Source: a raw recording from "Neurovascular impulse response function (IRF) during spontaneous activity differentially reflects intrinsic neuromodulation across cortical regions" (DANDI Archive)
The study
The authors image the dorsal cortex of awake, head-fixed mice during spontaneous activity and ask whether the coupling between neuronal activity and haemodynamics depends on neuromodulation.

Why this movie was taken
It is one of many resting-state recordings, not chosen for what it shows; no stimulus or drug is stated. A female Thy1-jRGECO1a mouse with EEG electrodes is seen through windows over both hemispheres, anterior up (the picture may be rotated or mirrored). Left: population neuronal calcium (jRGECO1a). Middle: norepinephrine (GRAB-NE). Right: total haemoglobin, i.e. blood volume. Each pixel shows change from its clip median, brighter being more: calcium -6.4 to +11.8% dF/F, GRAB -4.0 to +3.0% dF/F, haemoglobin -2.0 to +3.1 uM. Single cells are not resolved; outside the exposed cortex is black. It runs 0-54 s, 0.3 s per frame; in the middle and right panels every second frame is interpolated. Fluorescence was corrected for haemoglobin absorption, but vessel artefacts can remain; motion and bleaching were not corrected. Spatial scale not recorded. Recorded separately: pupil 17-21% of eye diameter until 20 s, peak 47% at 24-26 s, 20-26% after 34 s; body movement highest at 22-24 s.

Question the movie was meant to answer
How do calcium, norepinephrine and blood volume vary across the cortex over time, and how do they relate to each other and to arousal?

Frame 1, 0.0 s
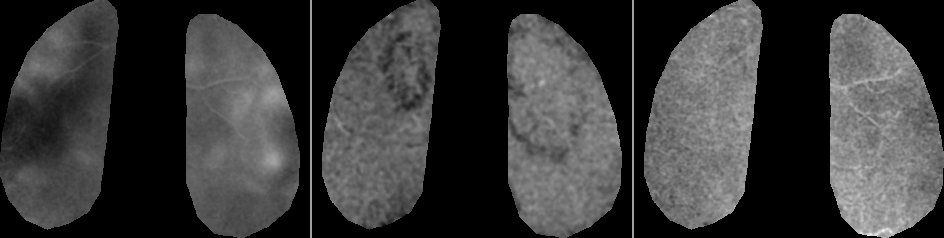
Jrgeco1a in Thy1-expressing neurons, largely excitatory pyramidal cells, reports pooled calcium from spiking and from activity in their processes. GRAB-NE senses extracellular norepinephrine, which in cortex comes from widely branching locus coeruleus axons. Total haemoglobin tracks blood volume, set by the tone of smooth muscle and pericytes on arterioles and capillaries. Known from other work, local activity dilates arterioles within about a second or two, whereas norepinephrine can both change neuronal excitability and constrict vessels. This recording can therefore test whether blood volume follows local calcium, brain-wide norepinephrine, or a mix that shifts with arousal.

The mouse is now in a low-arousal state, judging from its small pupil, and its cortex is active in patches. In the left hemisphere a broad mid-lateral territory, probably somatosensory, is relatively quiet while anterolateral cortex is more active; the right hemisphere instead has active lateral foci, so the two sides do not match at this instant. Norepinephrine is fairly even and shows no matching patches; its dark, curved anterior traces are probably vessel artefacts. Blood volume is also diffuse, somewhat higher on the right and in its branching surface vessels. One frame cannot show whether that reflects earlier activity.

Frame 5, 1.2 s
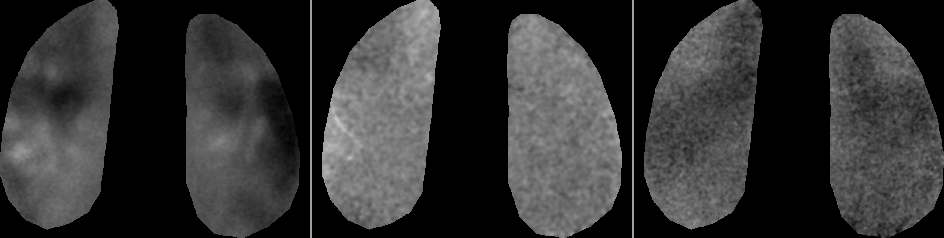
Cortical pyramidal networks are switching between brief, spatially distinct active states, each lasting a few tenths of a second. Calcium first fell across anterior and lateral cortex on both sides. Anterolateral territories then rose together and narrowed by 0.9 s to one compact focus per hemisphere, at mirrored positions, before largely fading by 1.2 s. Such pairing probably reflects callosal connections or shared thalamic drive. The match is only transient: left posterolateral cortex is now active while right lateral cortex is quiet.

Norepinephrine rises slightly at most and stays nearly uniform, so it does not follow these local bursts; its dark anterior curves vanished, supporting artefact.

Blood volume has dropped over both hemispheres. In the left one, the low band from anteromedial to mid-lateral cortex resembles the territory where calcium was low about 1 s earlier, as expected if vessels follow local activity with a delay, though one match could be coincidence.

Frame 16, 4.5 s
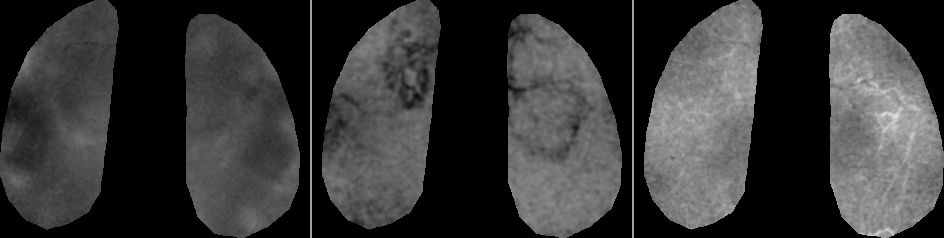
Neuronal activity now seems to drive a delayed vascular response in anterolateral cortex. A strong burst fires there in both hemispheres at 1.5 s, the second within about a second. Activity then jumps between territories: lateral foci at 1.8 s, a right anterior and anterolateral burst at 2.4 s, and a strong left lateral one at 2.7 s, so the hemispheres alternate as well as match. By 3.0 s anterior cortex on both sides falls about 5-6% below its median while posterior and lateral territories stay active. This abrupt switch probably reflects a synchronous down-state-like pause in recurrent excitation, since calcium there recovers by 3.9 s.

Anterolateral blood volume climbs on both sides by 1.8 s, while medial and lateral cortex are still low, and on the right it rises further to 3.0 s with the surface vessels standing out, when calcium beneath is already low. This lag of roughly a second fits arteriolar dilation triggered by the successive bursts. By 4.5 s the rise covers most of both hemispheres, wider than any single burst, so summed bursts or a shared influence may contribute.

Norepinephrine is slightly higher at 1.8 s, then settles lower without matching the calcium patches. Its new dark branching traces are probably residual vessel absorption or motion, not local transmitter loss.

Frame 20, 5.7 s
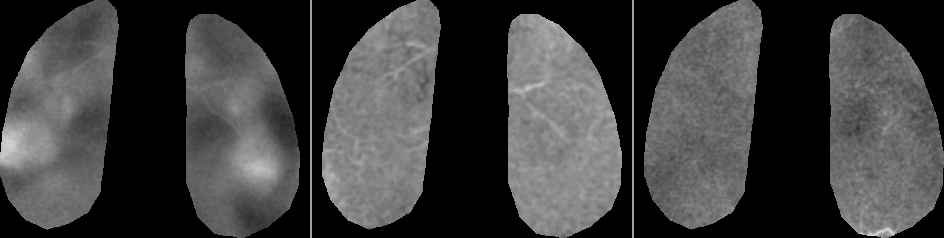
Cortical networks have gone through another pause and rebound, briefer than the one near 3 s. Anterolateral foci on both sides at 4.8 s give way by 5.4 s to a deep calcium fall across anterior and lateral cortex, sparing a left medial patch. Within 0.3 s strong posterolateral foci fire in both hemispheres, roughly mirrored, while the left medial patch falls quiet. This resembles a slow-wave down state followed by synchronized re-ignition, probably coordinated by callosal or thalamic input.

Blood volume peaks near 4.8 s, then falls across both hemispheres as surface vessels fade. The fall starts before the deepest pause and lacks its patchy pattern, so that pause cannot have started it. Fading of the earlier dilation, a shared vasomotor rhythm, or a small body movement recorded at 4-6 s are likelier.

GRAB-NE brightens by 1-2%, more on the left, as haemoglobin falls. Its vessel traces flip from dark to bright and its scalloped rings fade, supporting residual absorption, so much of this inverse relation may be optical rather than norepinephrine release.

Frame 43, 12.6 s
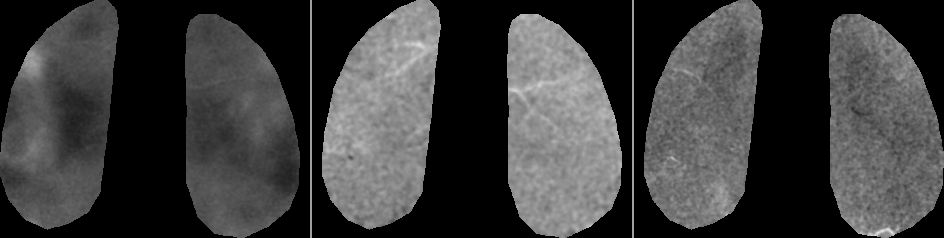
Cortical networks pass through a deeper pause, one that sweeps through rather than striking everywhere at once, and then rebound together. At 6.9 s left anterior cortex is almost silent while a right lateral focus fires strongly without a comparable left partner, so hemispheric pairing is not obligatory. By 8.1 s calcium is very low across left posterolateral cortex and reduced on the right. Recovery is patchy until a strong burst fires in lateral cortex of both hemispheres at 9.6-9.9 s; calcium is fairly even by 11.4 s, then medial cortex quietens again. This fits successive local down states and rebound, probably spreading through recurrent cortical or thalamic circuits.

Blood volume carries two components. Right lateral cortex keeps more blood than medial cortex around 8.1 s and again from 10.2 to 11.4 s, about a second after its bursts, supporting local dilation; on the left the burst is followed by little filling. Yet broad rises around 9.0 and 11.4 s, separated by falls, suggest shared vasomotion; the first follows the deep pause, so local firing alone explains it poorly.

GRAB-NE shifts fairly evenly and only roughly opposite to haemoglobin, with its vessel trunks flipping too, so norepinephrine release remains unproven.

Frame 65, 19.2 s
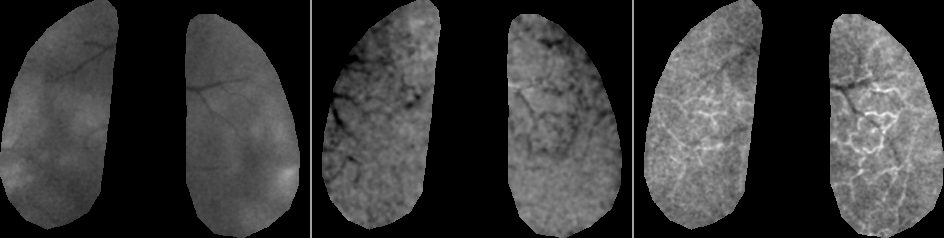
Pial arterioles now begin to dilate in a fine network while the pupil is still small, although average blood volume has not yet passed its peak near 4.8 s. Blood volume first reaches a low at 13.8 s, deepest medially, about a second after medial calcium was low on both sides, which supports local coupling. It then climbs slowly, lateral and anterior cortex first, until between 18.6 and 19.2 s a tortuous, looping network fills, most vividly in right mid-cortex. Its loops suggest arterioles; the straighter trunk running to the midline stays low and is probably a vein, not yet filling.

A broad medial calcium burst at 18.3 s, nearly mirrored and the strongest medial one so far, comes just before the steep part and could have triggered it. Stronger lateral bursts earlier produced no such network, so vasomotion or a shift in brain state probably adds to it.

GRAB-NE dims from about 16 s only along left lateral vessels; tissue stays near its earlier level until 18.6 s and falls as the arterioles fill. Falling norepinephrine could relax vessels, but this vessel-shaped and simultaneous loss more likely reflects residual haemoglobin absorption.

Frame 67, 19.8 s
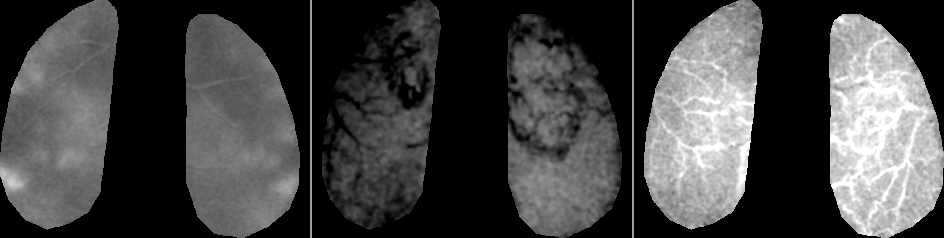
The arteriolar dilation has become general: within 0.6 s, blood volume rises by more than 1 uM through surface vessels and the tissue between them in both hemispheres. The looping mid-cortical network that filled first is now joined by long, straighter branches over right posterior cortex, while the trunk at the midline catches up last, consistent with arterioles leading and veins trailing.

Neuronal calcium does not rise on this scale. Paired posterolateral foci persist, the left one strengthening, but most cortex changes modestly. The earlier medial burst may have added to mid-cortical filling, but local firing cannot readily explain so broad a response, and a shared vasodilatory drive is likelier. It precedes the main pupil dilation and movement, yet both are already slightly above their previous level at 18-20 s, so it may belong to the first moments of arousal. In other head-fixed mice, sleep itself raises cortical blood volume two to five times more than sensory stimulation does (PMC7758068), so a sleep-related dilation is also possible.

GRAB-NE falls further on the left and anteriorly, with dark scalloped rings that do not follow the filled vessels, but changes little in right posterior cortex despite strong filling there. Residual absorption is thus uneven, and any norepinephrine withdrawal that might relax vessels remains unproven.

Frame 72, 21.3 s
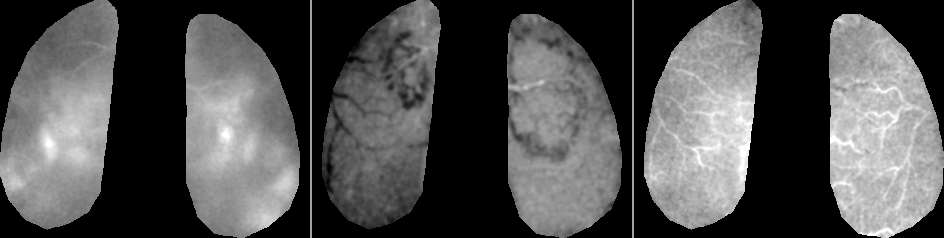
Mid-cortical networks in both hemispheres ignite together after a brief lull, perhaps as the mouse begins to arouse. The earlier posterolateral foci fade and calcium is fairly even, only slightly above its median, by 20.4 s. A right mid-cortical focus then appears at 20.7 s and a weaker left one at 21.0 s, and by 21.3 s both sides jump together by about 3-6% within broad active territories at roughly mirrored positions. The faint right lead could reflect callosal recruitment, but the near-simultaneous jump fits shared thalamic or arousal drive at least as well. Rising arousal is plausible because the pupil leaves its small range around 20 s and movement peaks from 22 s.

GRAB-NE bottoms near 20.4 s, then recovers by about 1.5% across both hemispheres, including right posterior tissue away from the dark rings. Haemoglobin falls by only about 0.2 uM meanwhile, too little for lifting absorption to explain most of it, so early norepinephrine release is possible, as is an effect of movement.

Vessels begin to empty, most clearly on the right, where looping arterioles thin; left medial cortex keeps its blood. This decline starts before the calcium surge, so any dilation that surge triggers has yet to arrive.

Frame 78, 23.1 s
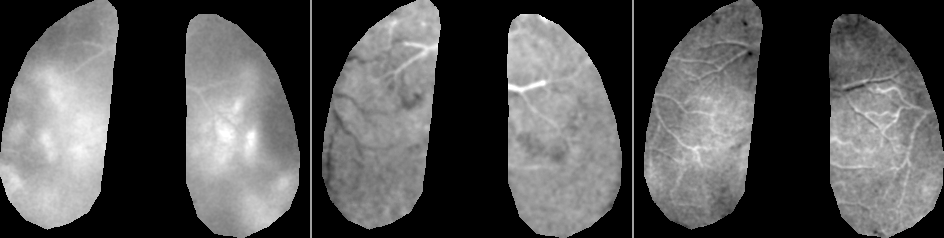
The cortex now shows the pattern expected of arousal, during the recorded peak of movement. After a brief pause at 21.6 s, calcium rises in mirrored mid-cortical foci, peaks at 22.2-22.5 s, then partly subsides while wide territory stays active. Anterior and right lateral cortex join less; limb sensorimotor networks are a plausible source.

GRAB-NE dips until 22.2 s, then climbs quickly across the left hemisphere and right anterior cortex, including tissue between vessels, but barely in right posterior cortex. The earlier recovery near 21 s was therefore not a sustained onset. Up to 22.8 s the climb is no larger than falling haemoglobin absorption would produce; afterwards it continues while haemoglobin barely changes, so locus coeruleus release may now contribute. The dark scalloped rings fade as blood volume falls, as residual absorption would.

Blood volume falls most anteriorly but persists in mid-cortex, where calcium was high, suggesting local dilation opposing a broader constriction. Norepinephrine could deepen that constriction, though the decline began before its clear rise. The paired dark and bright edges of the right anterior trunk suggest movement-related shift.

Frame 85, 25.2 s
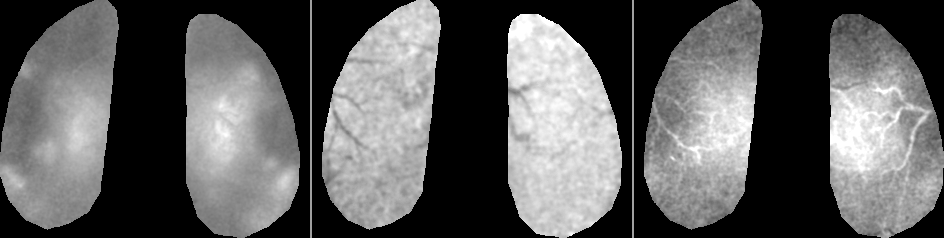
Local neurovascular coupling now dominates as the mouse reaches high arousal. Mid-cortical networks on both sides surge at 23.4-24.0 s, more broadly on the right, while the left adds a compact lateral focus. They then subside, apart from a brief right re-flare at 24.9 s. Left lateral cortex falls low relative to its neighbours, perhaps inhibited or losing drive as movement ends.

Blood volume rises in the same mid-cortical territories, strongest at 24.6-25.2 s, about a second after the calcium peak. Right lateral arterioles stay filled as calcium fades, while anterior cortex, which hardly joined the surge, stays low. This focal response contrasts with the general dilation near 19 s.

GRAB-NE climbs across both hemispheres to about 2% above its early level, now including right posterior cortex, as the pupil peaks. It rises even where haemoglobin rises, the opposite of simple residual absorption, so widespread locus coeruleus release is plausible. It is not proven: in another mouse of this study carrying a sensor that cannot respond to norepinephrine, fluorescence rose by a similar 1.7% over the whole cortex while that mouse moved and its pupil widened. Norepinephrine could restrain vessels outside the active territory, but that remains inference.

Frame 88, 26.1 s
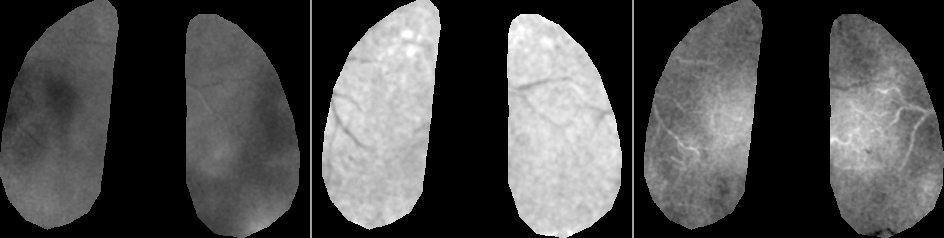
Cortical networks drop out of their movement-linked active state, although GRAB-NE stays high. At 25.2 s mid-cortex and paired posterolateral foci are still active. Calcium then falls, first in a left anterolateral patch at 25.5 s; a left lateral focus flares at 25.8 s, and by 26.1 s both hemispheres are low, with only weak right mid- and posterior activity left. Loss of movement-related drive, local inhibition or both could explain this.

GRAB-NE keeps rising on the left until it nearly matches the right, and is strongest anteriorly. If it reports norepinephrine, the transmitter does not set calcium moment by moment, although sensor kinetics and slow clearance could prolong its signal.

Mid-cortical blood volume falls by about 1 uM within 0.6 s, in step with calcium rather than a second behind it, so a shared constriction, perhaps noradrenergic, may cut across the local dilation; the end of movement is an alternative. As tissue dims, a tortuous right medial vessel that was also filled near 21 s stands out, probably an arteriole that stays dilated longer than the tissue around it. Tissue volume nonetheless remains highest where calcium had surged, which still fits local coupling.

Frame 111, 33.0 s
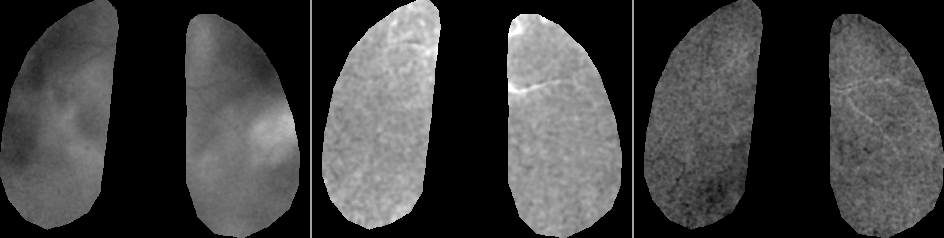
The cortex is coming down from arousal: blood volume swings down, while neurons return to separate bursts that the vessels hardly follow. GRAB-NE drops from its peak by 28.8 s but then fluctuates around a level about 1% above that before arousal, so clearance, or loss of any movement effect, is incomplete.

Medial mid-cortex is relatively active at 27.3-27.9 s on both sides, and blood volume rises there by 28.2-28.8 s, supporting local coupling. At 29.1 s lateral and anteromedial cortex of both hemispheres then fires in a strong burst, strongest on the left, yet volume drops everywhere by 29.4 s and stays low at 30.0 s in those same territories. Delayed norepinephrine-driven constriction could mask the local dilation, or the burst was too brief; fading drive could also contribute, since calcium is low almost everywhere at 30.6 s.

Blood volume recovers briefly at 31.2 s and falls again by 31.8 s. Lateral networks rebound in pairs at 31.5 s, the left outlasts the right at 31.8 s, and by 33.0 s the right dominates. No focal filling follows on the left.

The anterior trunks flip between dark and bright in GRAB-NE, and partly in calcium, so they are residual artefact.

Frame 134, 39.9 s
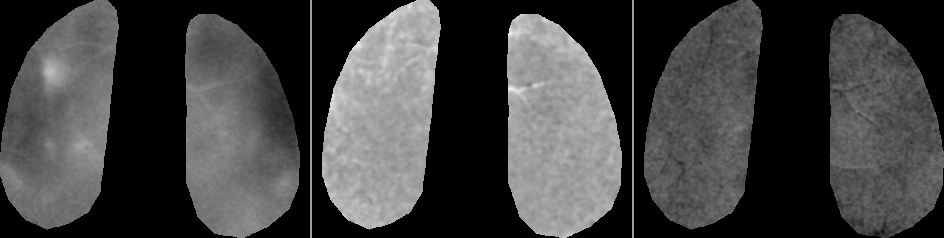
With arousal fading, cortical networks return to separate lateral bursts and pauses, and blood volume follows them only loosely. Right lateral firing at 33.0 s spreads or shifts anteriorly by 34.2 s, and mirrored lateral foci appear at 35.4 s. From 35.7 to 36.6 s lateral and anterolateral calcium falls deeply on both sides, a shared down-state-like pause. Paired medial mid-cortex fires at 37.8 s, several paired foci at 38.7 s, and paired anterolateral foci at 39.3 s; by 39.9 s only the left anterolateral one remains, so partners can switch off separately.

Blood volume rises at 33.6-34.2 s, mainly on the right. Local dilation after the right burst fits, but the rise extends beyond it and is gone by 35.4 s, and volume bottoms at 36.0 s. At 36.6 s volume recovers medially rather than beneath the earlier lateral foci. These swings are faster than typical vasomotion (about 0.1 Hz), so breathing or motion may contribute.

GRAB-NE dips and rebounds opposite to haemoglobin, with its anterior rings reversing, probably artefact. After 36 s it jumps up and down by nearly 1% across the cortex from one 0.6 s sample to the next, too regularly to read as transmitter release; breathing or motion is likelier. There is no sign of another sustained surge.

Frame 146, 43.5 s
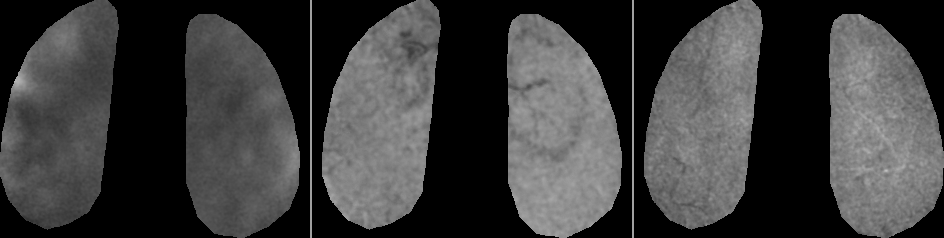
Cortical blood volume swings from a low into a general rise at low arousal, without a neuronal burst that would account for it. Volume bottoms at 42.0 s, deepest in mid-cortex, then climbs by about 1 uM through both hemispheres by 43.5 s. Looping right mid-cortical vessels and a straighter posterior branch fill, while small left posterolateral vessels lag.

Neuronal networks meanwhile alternate quickly. A strong left lateral focus fires at 40.8 s and a weaker right one follows at 41.1 s, then mirrored anterolateral territories fall nearly silent at 41.7 s, probably a shared down state. Left lateral activity rebounds at 42.3 s, right posterolateral and medial foci follow at 42.9-43.2 s, and calcium is then low almost everywhere except the left lateral edge. A second after the lateral bursts volume is at its lowest, and the later filling is too broad and medial to be their local response, so a shared vascular or mechanical influence is likelier.

GRAB-NE falls as haemoglobin rises, not before, and its anterior rings flip from bright to dark. This suggests residual absorption, though norepinephrine withdrawal that relaxes vessels is not excluded.

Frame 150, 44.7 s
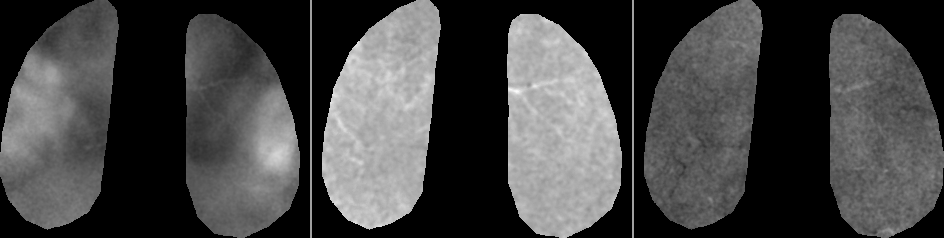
The vascular swing completes itself too fast for typical vasomotion: blood volume peaks at 43.8 s, then falls through both hemispheres by 44.7 s as the looping and posterior vessels fade. Volume has gone from low to high and back in under 3 s. Paired bright and dark edges along a right mid-cortical vessel suggest that motion contributes.

Cortical networks meanwhile reactivate laterally. Roughly mirrored anterolateral foci appear at 43.8 s, stronger on the left, and right lateral cortex joins at 44.1 s. Left lateral cortex nearly silences at 44.4 s, yet by 44.7 s broad left and strong right lateral territories are active while right anterior and medial cortex quietens, resembling local down states followed by rebound. This activity is too recent to have shaped volume, given the earlier lag.

GRAB-NE brightens everywhere as haemoglobin falls, and its right mid-cortical ring fades. With the pupil still small, residual absorption is likelier than a norepinephrine surge, although the right anterior trunk, bright in both signals, points to motion as well.

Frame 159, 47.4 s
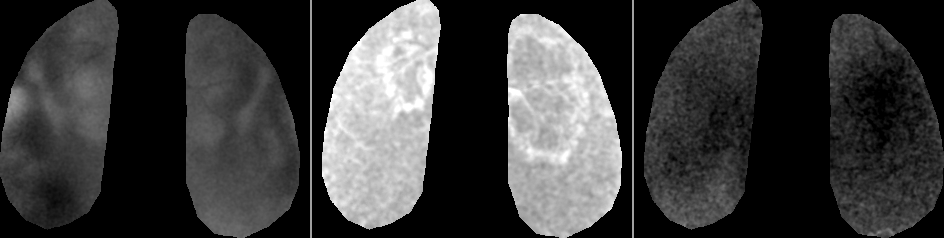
Cortical blood volume falls into its deepest low of the recording at still-low arousal, and its pattern partly follows earlier neuronal activity. The lateral calcium bursts collapse by 45.0 s, yet right lateral cortex keeps more blood at 45.6 s, about 0.9 s after its burst; the left shows no matching response. Volume recovers broadly at 46.2 s, then drops to its lowest by 47.4 s, deepest in right mid-cortex and left mid-medial cortex. Calcium was low in overlapping medial territories at 46.2-46.5 s, consistent with fading vasodilatory drive, but the wider fall suggests an additional shared influence.

Cortical networks keep alternating. A left mid-medial focus at 45.6 s and right lateral firing at 46.5 s lead to a paired lateral burst at 47.1 s, the strongest left lateral burst so far, which collapses within 0.3 s into quiet, deepest in left posterior cortex. It is too recent for a vascular response.

GRAB-NE falls sharply at 45.6 s without a matching haemoglobin rise, so residual absorption alone is insufficient; dark trunks in both signals suggest motion. Its final brightening as volume falls could include constricting norepinephrine, but the small pupil and the returning scalloped rings, now bright, favour artefact.

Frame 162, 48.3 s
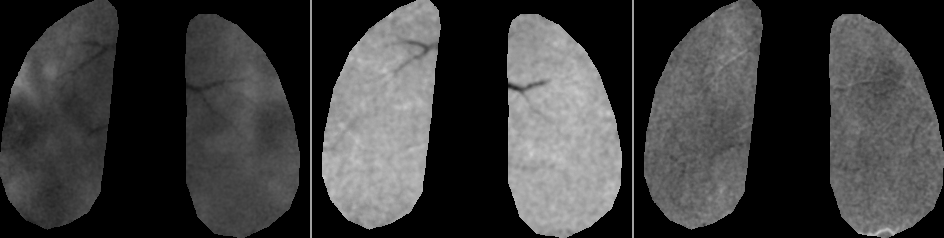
Cortical blood volume is recovering from the deep low at low arousal, and the recovery looks mostly shared rather than locally driven. Volume rises through both hemispheres by 47.7 s and is nearly even by 48.3 s, with right anterolateral cortex trailing. Fine anterior surface vessels reappear, so relaxing arterioles are plausible, though the speed again leaves room for breathing or motion.

Neuronal networks rebound as this begins. Left posterior cortex, almost silent at 47.4 s, fires broadly by 47.7 s, with a weaker right medial and posterior response, while lateral territories fall low, especially on the right. By 48.0 s posterolateral foci remain on both sides, and by 48.3 s calcium is low except in left anterolateral cortex. This rebound is too recent to have started the refilling. The paired lateral burst at 47.1 s comes early enough to add to lateral volume, but medial cortex, which it did not include, refills just as strongly.

GRAB-NE falls as haemoglobin rises, its rings dissolve and anterior trunks darken, as they do in calcium. This reversal further weakens the case for constricting norepinephrine at 47.4 s.

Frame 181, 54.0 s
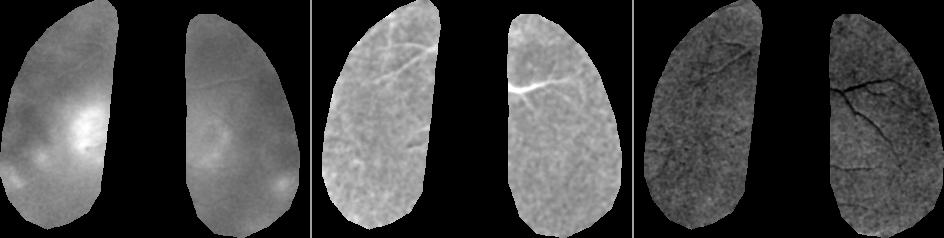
Cortical networks shift their active territories from lateral to medial and end in a strong medial burst, with the pupil still small although body movement is picking up again. A left mid-lateral focus with a weaker right partner fires at 49.2 s, and calcium is low nearly everywhere by 50.1 s. Anterolateral territories rebound by 51.0 s, the right first, a left lateral burst with a weaker right partner fires at 51.6 s, and paired mid-cortical foci follow at 52.2 s. By 54.0 s left medial cortex fires intensely, while its right counterpart forms a weaker ring, perhaps recruited through callosal or shared thalamic input.

Blood volume falls by 50.1 s, recovers, then falls again by 54.0 s as right surface vessels darken. At 52.2 s right anterolateral cortex holds more blood, 1.2 s after its calcium rise, fitting local dilation, but the left shows no clear match. The final burst is too recent to have a vascular response.

GRAB-NE again mirrors haemoglobin, trunks included, so the final brightening is probably residual absorption, which may also lift the diffuse calcium rise. The rise near 25 s remains the only large, sustained one, though movement may have contributed to it.

